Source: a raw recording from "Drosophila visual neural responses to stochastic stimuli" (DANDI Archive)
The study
The authors alter ion channel expression in single cell types of the motion-detection circuit of living fruit flies, and ask how the timing of inputs sets the speed tuning of direction-selective T4 (light edges) and T5 (dark edges) cells. T4 receives excitation from Mi1 and Tm3 and inhibition from Mi4 and CT1.

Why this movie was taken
It is one of many recordings made to compare control and manipulated flies; it was not chosen for what it shows. By its label (T4T5_GC6f_Mi1) this female is a genetic control: Mi1 driver, no manipulation. T4 and T5 express GCaMP6f (brighter when calcium rises), imaged by two-photon (930 nm) in the optic lobe. Left: fluorescence, fixed contrast. Right: dF/F against each pixel's 25th percentile in this clip, -27.6% (black) to +418.1% (white), dim pixels damped. Only the first 780 of 11199 raw frames, 4 averaged per frame: 195 frames, 0 to 59.69 s, assuming 13 Hz (the series header says 3 Hz, taken as an error). Visual stimuli were used in the session, but their identity and timing here are not stored. Stripes or uniform flicker are probably stray stimulus light; motion correction can leave black margins and jumps. Smoothed 1 px, enlarged 2x; scale not recorded; orientation may be rotated or mirrored.

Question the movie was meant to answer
Does calcium in T4 and T5 change during this first minute of the session, and if so, when, where and how strongly?

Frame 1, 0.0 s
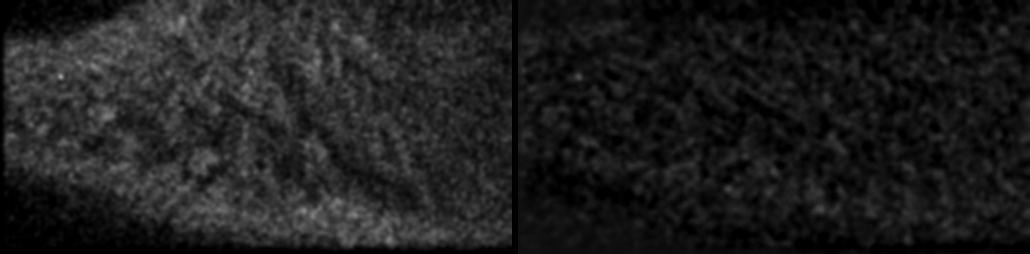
T4 and T5 neurons are the first direction-selective cells in the fly's motion pathway, and here their processes sit near resting calcium. T4 dendrites in medulla layer 10 compare excitation from Mi1 and Tm3 with inhibition from Mi4 and CT1, offset in space and time, so a light edge moving the preferred way depolarises the cell; T5 does the equivalent for dark edges in the lobula. In other work, depolarisation opens voltage-gated calcium channels, and the four subtypes of each send axons to four lobula plate layers, one per cardinal direction. GCaMP6f reports that calcium with a lag of a few hundred milliseconds. The study asks how input timing sets speed tuning; this fly's Mi1 cells are unmanipulated, so its responses serve as a baseline.

The labelled processes form a compact band along the lower margin, with oblique, crossing neurites above it. That arrangement resembles medulla layer 10, where T4 dendrites lie, bordering the second optic chiasm, through which T4 axons run in bundles toward the lobula plate [PMC6797552]. A lobula or lobula plate layer is not excluded. The dark oblique gaps are probably bundles of unlabelled transmedullary axons, or tracheae. GCaMP6f is dim but visible throughout, as expected at low calcium, and dF/F is low and grainy. The slightly brighter specks along the lower margin are too weak to separate from photon noise, so no process can yet be called active.

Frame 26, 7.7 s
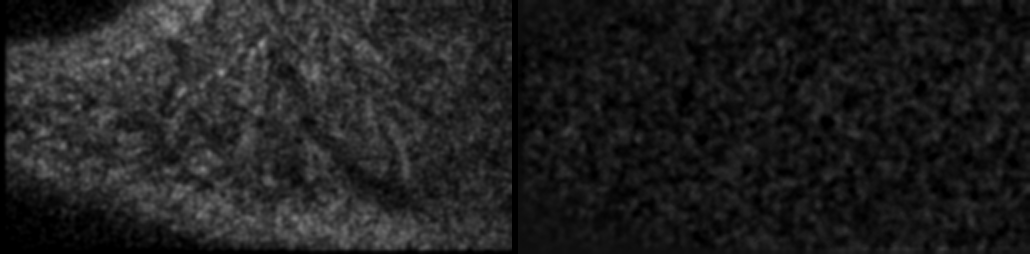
T4 and T5 stay near resting calcium through most of these first eight seconds. The one exception is a small rise at 0.3–0.6 s at the broad end, in the lower band and near the upper edge, averaging about 25% dF/F and gone by 0.9 s. It may be a brief weak response as the recording starts, or the tissue settling. After that no patch of GCaMP6f signal rises and then decays over successive moments, and the dF/F grain reshuffles each time.

Quiet processes fit what is known from other work: these cells have little spontaneous calcium activity, and their calcium signal is sharply rectified, so small depolarisations, and hyperpolarisation by null-direction motion, leave little trace. Probably no effective preferred-direction edge is crossing the receptive fields sampled here. A blank or static screen would do this; the stray light in unlabelled areas stays low and steady, which agrees, though weak responses could still lie below the noise.

Thin neurites among the dark gaps become sharper or fainter, including a beaded one that is clear at 7.7 s. With no matching dF/F rise, this is more likely the brain shifting slightly through the focal plane than calcium entry.

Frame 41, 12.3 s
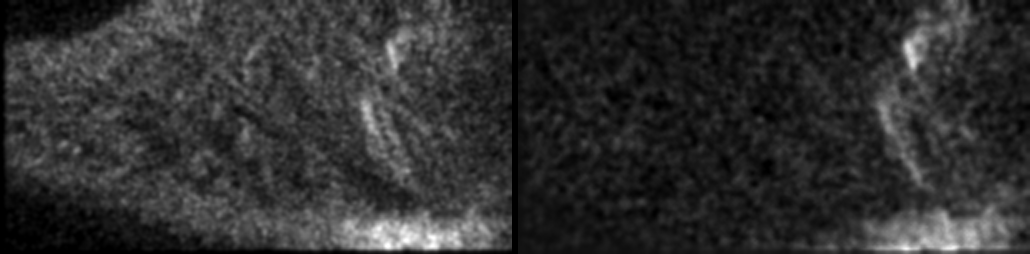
A group of T4/T5 processes at the broad end has now taken up calcium, the first strong response in this clip. They were near rest at 11.7 s and begin to rise faintly at 12.0 s. By 12.3 s GCaMP6f is bright in a patch along the lower margin, in thin oblique neurites above it and in a short segment higher up, with dF/F above 250% at the brightest points. The tapered end stays dark.

Such a fast, local rise along individual neurites fits depolarisation opening voltage-gated calcium channels; neither stray light nor tissue shift would produce so large and local a gain. The marginal patch is probably T4 dendrites in medulla layer 10 and the neurites their axons, although a terminal layer is not excluded. Light in unlabelled areas has been rising since about 9 s, along a time course shared with other control flies, so the screen is probably brightening. A light edge has probably reached one part of the retinotopic map, which would drive T4 rather than T5.

A diffuse rise of about 30% near the lower margin toward the tapered end at 9.2–9.8 s, gone by 10.8 s, is probably an earlier weak response elsewhere in the map.

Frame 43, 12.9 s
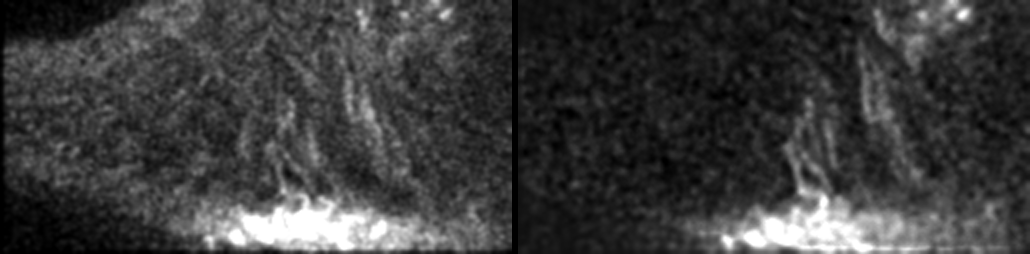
The T4/T5 response is travelling across the tissue. At 12.3 s calcium was highest in the marginal band toward the broad end. By 12.6 s the active band has widened toward the tapered end, and by 12.9 s its peak lies there, while the part that responded first is dimming. The brightest processes now exceed the top of the dF/F scale, 418%, so their true peak is hidden. New neurites light up on the same side, and in the band they run into the brightest stretch, so band and neurites probably belong to the same cells.

Successive recruitment of neighbours, with calcium falling behind the front, is what a moving edge should produce in a retinotopic array: each column depolarises as the edge crosses its receptive field. Spread from cell to cell is a less likely explanation. Near the upper edge, a separate cluster of round, probably bouton-like spots peaks at 12.6 s and partly fades. It may be axon terminals in the neighbouring lobula plate. Neurites leaving a continuous band for a region with bouton-like spots fit T4 axons leaving their dendritic layer, but do not prove it.

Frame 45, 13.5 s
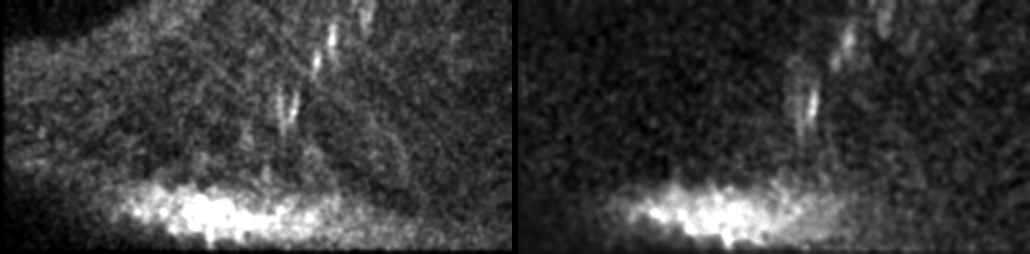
The T4/T5 response keeps moving toward the tapered end as calcium falls behind it. Between 12.9 and 13.5 s, the front of the marginal band recruits processes that had been near rest, while the broad-end part drops to a faint glow. A pair of bright neurite segments stays in place from 13.2 to 13.5 s, so this advance is recruitment of new processes rather than sideways drift.

Short neurite segments follow a similar order: one near the upper edge peaks at 13.2 s, and two nearer the tapered end are brightest by 13.5 s. Both sets are probably carrying the same retinotopic sequence, as neighbouring columns depolarise in turn under one moving edge.

The round cluster and the branches that joined the band have faded. Calcium clearance probably explains much of this, but the branches dim within 0.3 s while a segment just above brightens, so a small focal shift may contribute.

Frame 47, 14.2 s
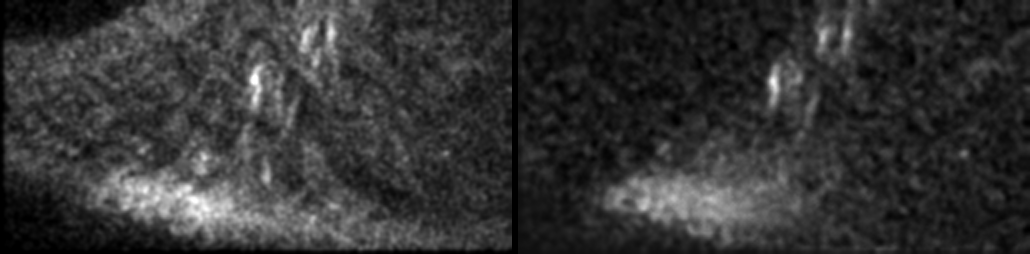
The T4/T5 response is now ending in the marginal band, while single neurites are still being recruited in sequence. The band advances a little further toward the tapered end by 13.8 s, but these last processes respond more weakly. By 14.2 s GCaMP6f has fallen by roughly a third to two-fifths along the tapered part of the band, where dF/F still averages over 100%. With no strong new recruitment, calcium extrusion and GCaMP6f unbinding probably dominate. The edge may have left the visual field sampled by this plane, stopped or lost contrast.

Above the band, the neurite pair that was bright at 13.5 s fades as segments nearer the tapered end appear at 13.8 s; the furthest of these is strongest at 14.2 s. This supports columns depolarising in turn, though a small focal shift could also redistribute brightness among such thin processes. Their continued activity as the band falls could mean that they belong to other cells, or that they are the obliquely running axons of the last dendrites recruited. A faint haze above the band is too diffuse to assign.

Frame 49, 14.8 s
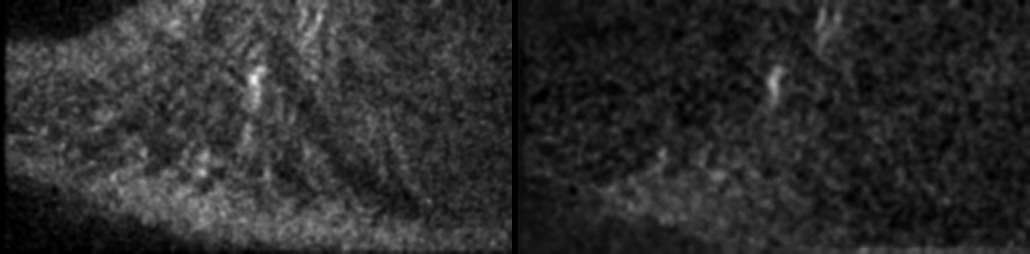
The T4/T5 processes in the marginal band are returning to rest, ending a response of nearly three seconds. GCaMP6f drops by roughly half by 14.5 s and averages only about 50% dF/F in the brightest remaining stretch by 14.8 s. No processes beyond the former front are recruited, so the decline probably reflects calcium extrusion and buffering with little new entry. In other neurons GCaMP6f itself takes a few hundred milliseconds to decay, so the underlying calcium probably fell sooner than the signal suggests.

The neurites near and above the centre lag behind. The upper cluster weakens steadily, while the single segment nearest the tapered end stays bright at 14.5 s and is shorter and dimmer by 14.8 s. It was among the last recruited, so later depolarisation is the simplest explanation, though slower clearance is possible. Fine oblique neurites sharpen at 14.5 s without a clear dF/F rise, so a small focal shift probably exposes them.

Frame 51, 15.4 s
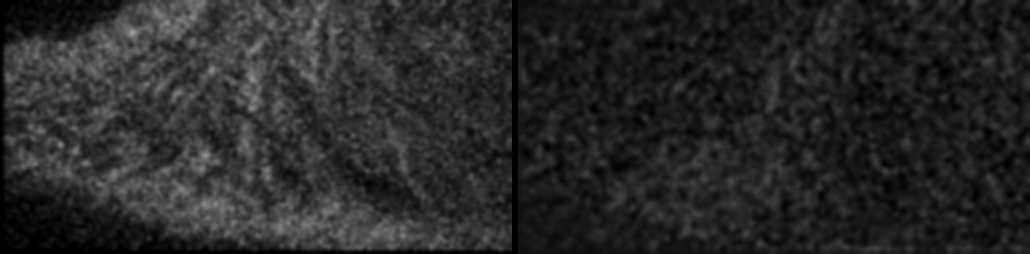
The T4/T5 processes are back near resting calcium about three seconds after the strong response began. The single bright neurite drops most between 14.8 and 15.1 s and leaves only a faint trace in dF/F by 15.4 s, as does the upper cluster. The marginal band's glow sinks into the grain, and nothing new is recruited.

The late neurite stays faintly visible in place as its dF/F falls, so falling calcium probably explains the loss better than the process leaving the focal plane, though a small shift could add to it. Its steep drop also argues against unusually slow clearance, favouring late depolarisation for its lag. Pumps and exchangers are probably removing the remaining calcium with little further entry.

No sustained response follows, which fits motion detectors that are active only while an effective edge crosses their receptive fields. Whether the stimulus ended, paused or moved out of view remains unknown.

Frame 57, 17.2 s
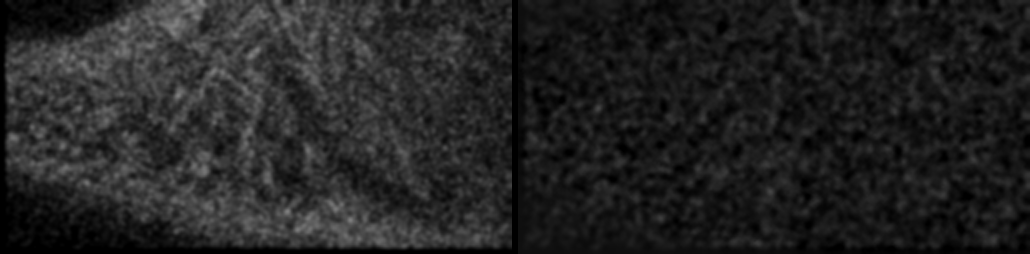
The T4/T5 processes finish clearing calcium from the response and then stay at rest. The last faint dF/F streak, along the late-responding neurite near the centre, is still visible at 15.7 s, barely at 16.0 s and lost in the grain by 16.3 s. The weak haze above the marginal band disappears over the same time. This slow tail, after the steep drop before 15.4 s, probably combines the final extrusion of calcium with its release from GCaMP6f and other buffers.

No process is recruited again through 17.2 s, so the cells show neither a rebound nor a repeat of the wave. Probably no effective preferred-direction edge is crossing the sampled receptive fields, although subthreshold or null-direction input would be invisible here.

A branched neurite near the centre is sharply outlined at 17.2 s without a matching dF/F rise, so a small focal shift probably exposes it, rather than calcium entry.

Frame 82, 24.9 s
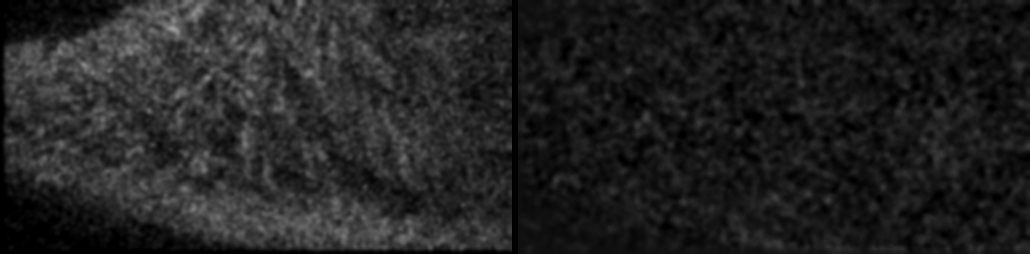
T4 and T5 stay mostly at rest for nearly eight seconds, and the one brief disturbance looks more like brain movement than a visual response. At 18.5 s, dF/F rises modestly in several oblique neurites, in rounded patches at the broad end, and along the lower edge toward the tapered end. At 18.8 s the neurites have faded but the broad-end patches are at their strongest, nearly 45% on average. All but a faint tapered-end glow has gone by 19.7 s. The tissue is displaced throughout, leaving blank margins after motion correction, so a different plane was probably sampled. The rise is far weaker than the 12–15 s wave, with no march along the marginal band, but a small calcium transient in the broad-end patches cannot be excluded.

From about 20 to 25 s the stray light in unlabelled areas falls, as in other control flies, so the screen is probably darkening. In one of those flies T4/T5 processes respond then, but no clear response follows here. Dark edges drive T5, so this silence suggests that the processes that responded earlier are mainly T4, though a dark edge moving in a non-preferred direction would also leave them quiet.

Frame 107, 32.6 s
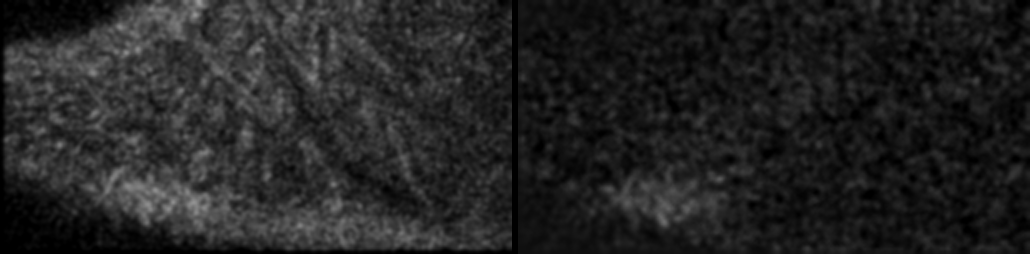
T4/T5 processes at the tapered end have taken up calcium again, ending about 16 seconds in which no clear response followed the first wave. The cells stay near rest through 32.3 s. By 32.6 s, GCaMP6f is brighter in one compact patch of the marginal band, with dF/F roughly 100% at its brighter points, well below the earlier peak.

The patch is confined to one stretch of the band, without the tissue displacement seen at 18.5 s, so depolarisation and voltage-gated calcium entry explain it better than movement. Oblique neurites elsewhere are sharply outlined, but they show no dF/F rise, so focus probably accounts for their clarity.

The first wave began at the broad end and reached this stretch last, at about 13.8 s, so the same part of the retinotopic map now responds first. An edge has probably entered from the other side of the sampled visual space. Stray light has been low since about 26 s, so the screen was probably dark before this response, as it was before the first. A single active moment cannot show whether the activity is travelling, or whether it is rising or already fading.

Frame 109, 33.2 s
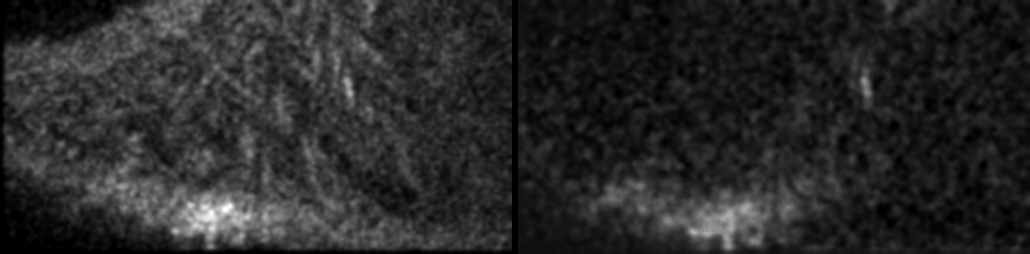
The T4/T5 response is travelling again, this time from the tapered end toward the broad end, the reverse of the first wave. The patch at 32.6 s was still rising: by 32.9 s calcium is higher there and in neighbouring processes, and by 33.2 s the peak has moved along the marginal band while the first part dims. Short neurites above follow the same order, a weak segment near the centre at 32.9 s, then a brighter one nearer the broad end at 33.2 s. A second edge is probably crossing the retinotopic map the opposite way, depolarising columns in turn.

Each lobula plate layer prefers one direction, so opposite waves through the same stretch of one band fit a dendritic layer better than a single terminal layer: medulla layer 10, or lobula layer 1, holds the dendrites of all four subtypes together. Two adjacent, oppositely tuned terminal layers are less likely, because the active band has not shifted consistently across its thickness. Oblique motion sharing one preferred component could also drive a single subtype both times.

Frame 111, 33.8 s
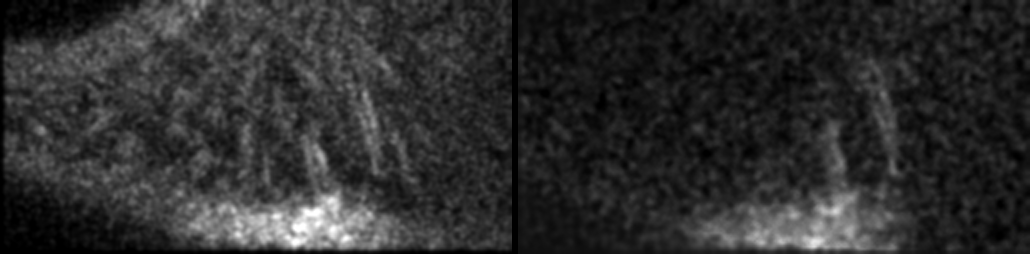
The T4/T5 wave keeps moving toward the broad end, with calcium entering new processes at its front and being cleared behind. At 33.5 s the bright stretch of the marginal band lengthens as discrete spots join it. By 33.8 s the peak lies at these later recruits, a weaker front extends beyond them, and the tapered-end part that was still glowing at 33.2 s has returned almost to rest. That steady order strengthens the reading of an edge depolarising columns in turn, opposite to the first wave.

A neurite near the centre takes up calcium along much of its length at 33.5 s, together with the stretch of band it enters, so the two probably belong to the same cells. It then weakens while its base stays bright, perhaps because a thin process clears calcium faster, though a focal shift could contribute. Above, the short segment gives way to longer neurites nearer the broad end, matching the band's sequence.

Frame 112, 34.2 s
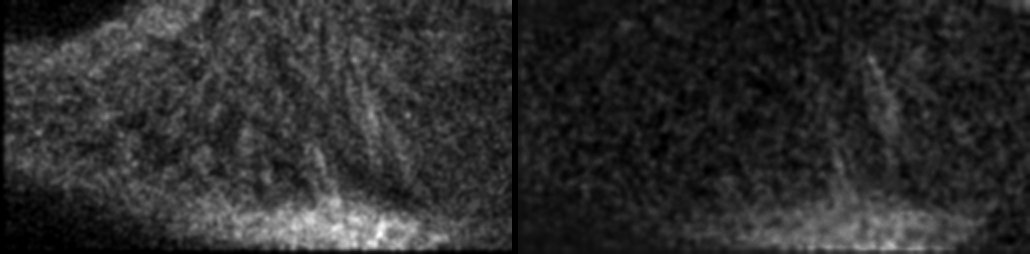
The T4/T5 wave advances again toward the broad end, but its newest recruits take up less calcium than those before them. By 34.2 s the marginal band is active well beyond the weak front seen at 33.8 s, while the former peak has lost about a third of its dF/F. The result is a broader, more even glow with no spot as strong as before. New columns are probably still depolarising as the edge reaches them, while extrusion already dominates behind. The first wave was also weaker in this broad-end stretch than near the centre, so weaker input there, or only part of those processes lying in the imaging plane, is a likely cause of the lower gain.

The neurite that joins the band near the centre keeps a faint signal mainly toward its base, and the longer neurites nearer the broad end lose their lower stretch while their upper part stays active. Calcium clearance fits the overall decline, but the uneven loss along single processes and their slightly changed outlines suggest a small focal shift as well, so these neurites cannot show the direction in which calcium is falling.

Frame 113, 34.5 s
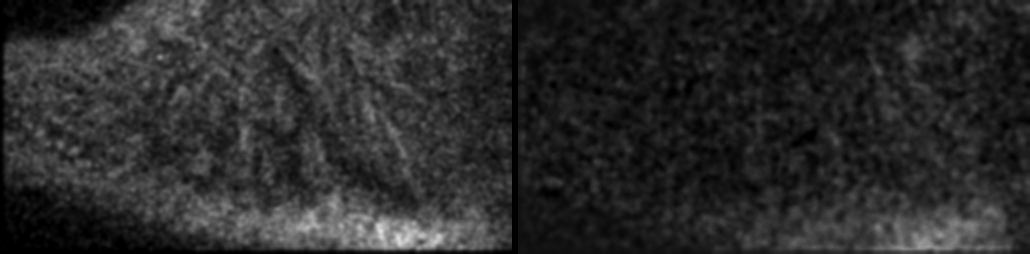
The T4/T5 wave takes another step toward the broad end. By 34.5 s the brightest stretch of the marginal band lies in processes that were only weakly active at 34.2 s, while the stretch below the centre has lost most of its dF/F. The newest processes have nearly doubled their signal since 34.2 s, so some of them were still filling with calcium then. Even so, the new peak is no stronger than the one at 34.2 s and about a third below that at 33.8 s, so the response does weaken toward the broad end. The active part is compact again, as expected if an edge keeps depolarising new columns while extrusion clears those behind.

Above the band, the neurite near the centre is almost lost in the grain, and the longer neurites keep only a faint trace. A small patch near the upper edge, further toward the broad end, brightens slightly, perhaps the next recruit in that sequence. One oblique neurite sharpens without a dF/F rise, so a focal shift probably exaggerates how abruptly the others faded.

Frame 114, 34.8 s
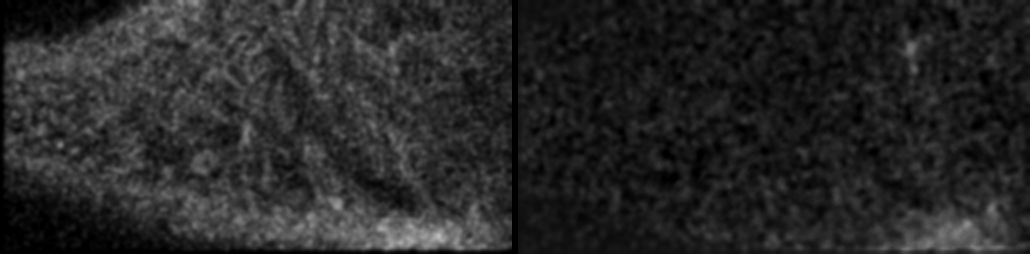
The T4/T5 wave is contracting toward the broad end, with calcium now falling in most of the processes it recruited. By 34.8 s the marginal band keeps only a compact glow at its broad end, and the stretch back toward the centre, still faintly active at 34.5 s, has sunk almost to rest. What remains is also dimmer than the previous peak, and no clear front extends beyond it, so extrusion probably now outpaces new entry. The edge may be leaving the receptive fields sampled here, although the imaged part of the band also ends close by.

Near the upper edge, the small patch that was faint at 34.5 s becomes a brighter, short segment, supporting the guess that it was the next recruit. As in the first wave, these upper processes are still gaining calcium while the band declines. Neurites near the centre look crisper without any dF/F rise, so a slight focal shift may exaggerate the band's loss.

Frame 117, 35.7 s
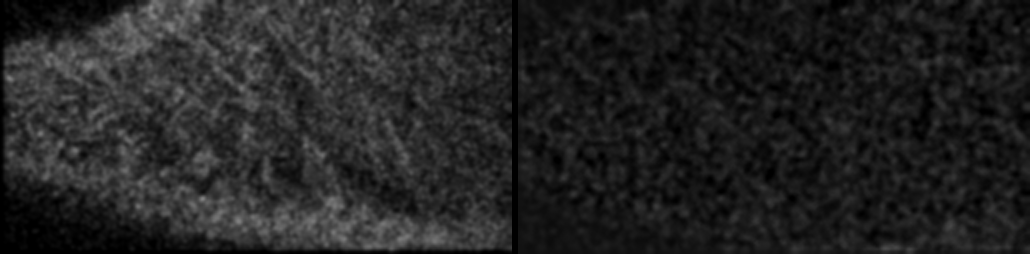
The T4/T5 processes are returning to rest, ending a second response that lasted about three seconds. GCaMP6f in the marginal band loses about half its gain by 35.1 s, leaves only faint spots at the extreme broad end by 35.4 s, and is close to the grain by 35.7 s. With no front advancing beyond the last recruits, calcium extrusion and release from the indicator probably account for this fast decline.

The short upper segment, still rising at 34.8 s, also dims by 35.1 s and is gone by 35.4 s. Some upper neurites nearest the tapered end, which approached 100% dF/F around 14 s, have stayed at rest throughout this wave, although the band itself responded along nearly its whole length both times. That selectivity is expected if those neurites are axons of cells that prefer the first direction, while the band mixes dendrites of oppositely tuned subtypes.

The band and oblique neurites keep their resting fluorescence, which argues against simple loss of focus. The two waves crossed the band in opposite order, the first about 25% faster, as expected if edges of roughly similar speed crossed the same map in opposite directions.

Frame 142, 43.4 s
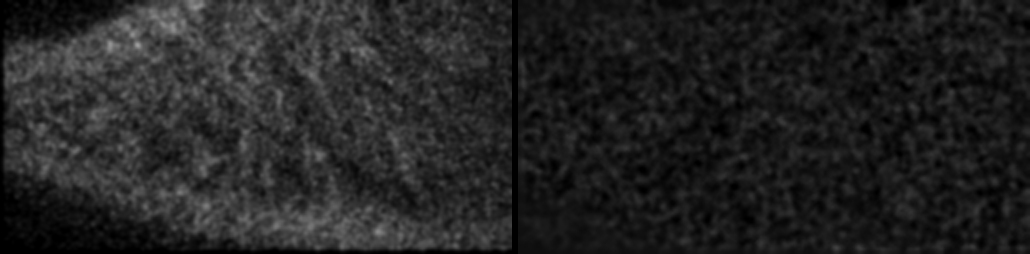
A smaller group of T4/T5 processes takes up calcium after the second wave has ended. It lies just above the marginal band toward the tapered end: dF/F is faint at 36.9 s, strongest from 37.5 to 38.2 s at about 44% on average with a few brighter spots, weak by 39.4 s and lost in the grain after 40 s. The rise is diffuse, well below either wave, and shows no clear march. Neurites elsewhere sharpen without a dF/F rise, so focus changes too, but a local rise at successive moments favours calcium entry.

The faint rise at 9.2–9.8 s partly overlapped this place but also reached the band, and it was shorter. It came about three seconds before the first wave peaked at the broad end; this one peaks about three seconds after the second wave peaked there. That mirrored timing, which the band follows too, makes the earlier rise more likely to be a real response. These processes probably view space beyond that seen by the broad-end processes, perhaps in another layer or neuropil, and an edge crosses both in opposite order.

All sampled processes then rest through 43.4 s.

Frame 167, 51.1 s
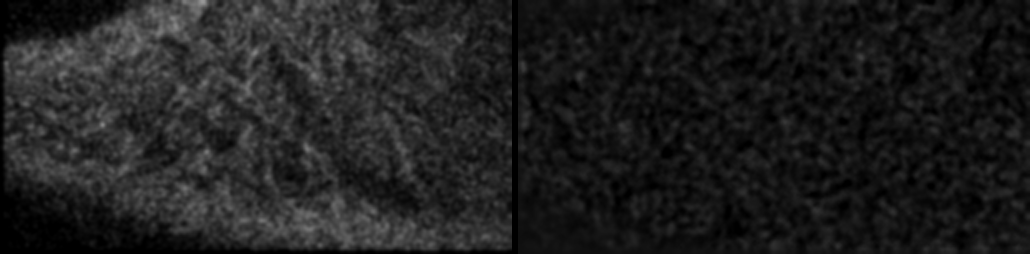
T4 and T5 stay near resting calcium for nearly eight more seconds. No group of processes gains GCaMP6f signal above the grain, either in the marginal band or in the neurites above it, and the isolated specks in dF/F do not persist from one moment to the next. A wave like the earlier two, each lasting about three seconds, would have been seen, although a brief or weak response could be missed.

The return to a stable baseline after two strong waves shows that these cells were not left with a lasting calcium load. It fits calcium entry that depends on an effective edge, with pumps and exchangers holding calcium low in between. Oblique neurites repeatedly sharpen and fade without a dF/F rise, so small focal shifts continue but do not by themselves imitate a wave.

Stray light in unlabelled areas falls from about 46 s to the end of this stretch, so the screen is probably darkening again. T4/T5 processes in another control fly respond at about 47 s, yet these stay silent, as they did in the previous darkening. Both waves came as the light rose, which again points to T4, driven by light edges, rather than T5.

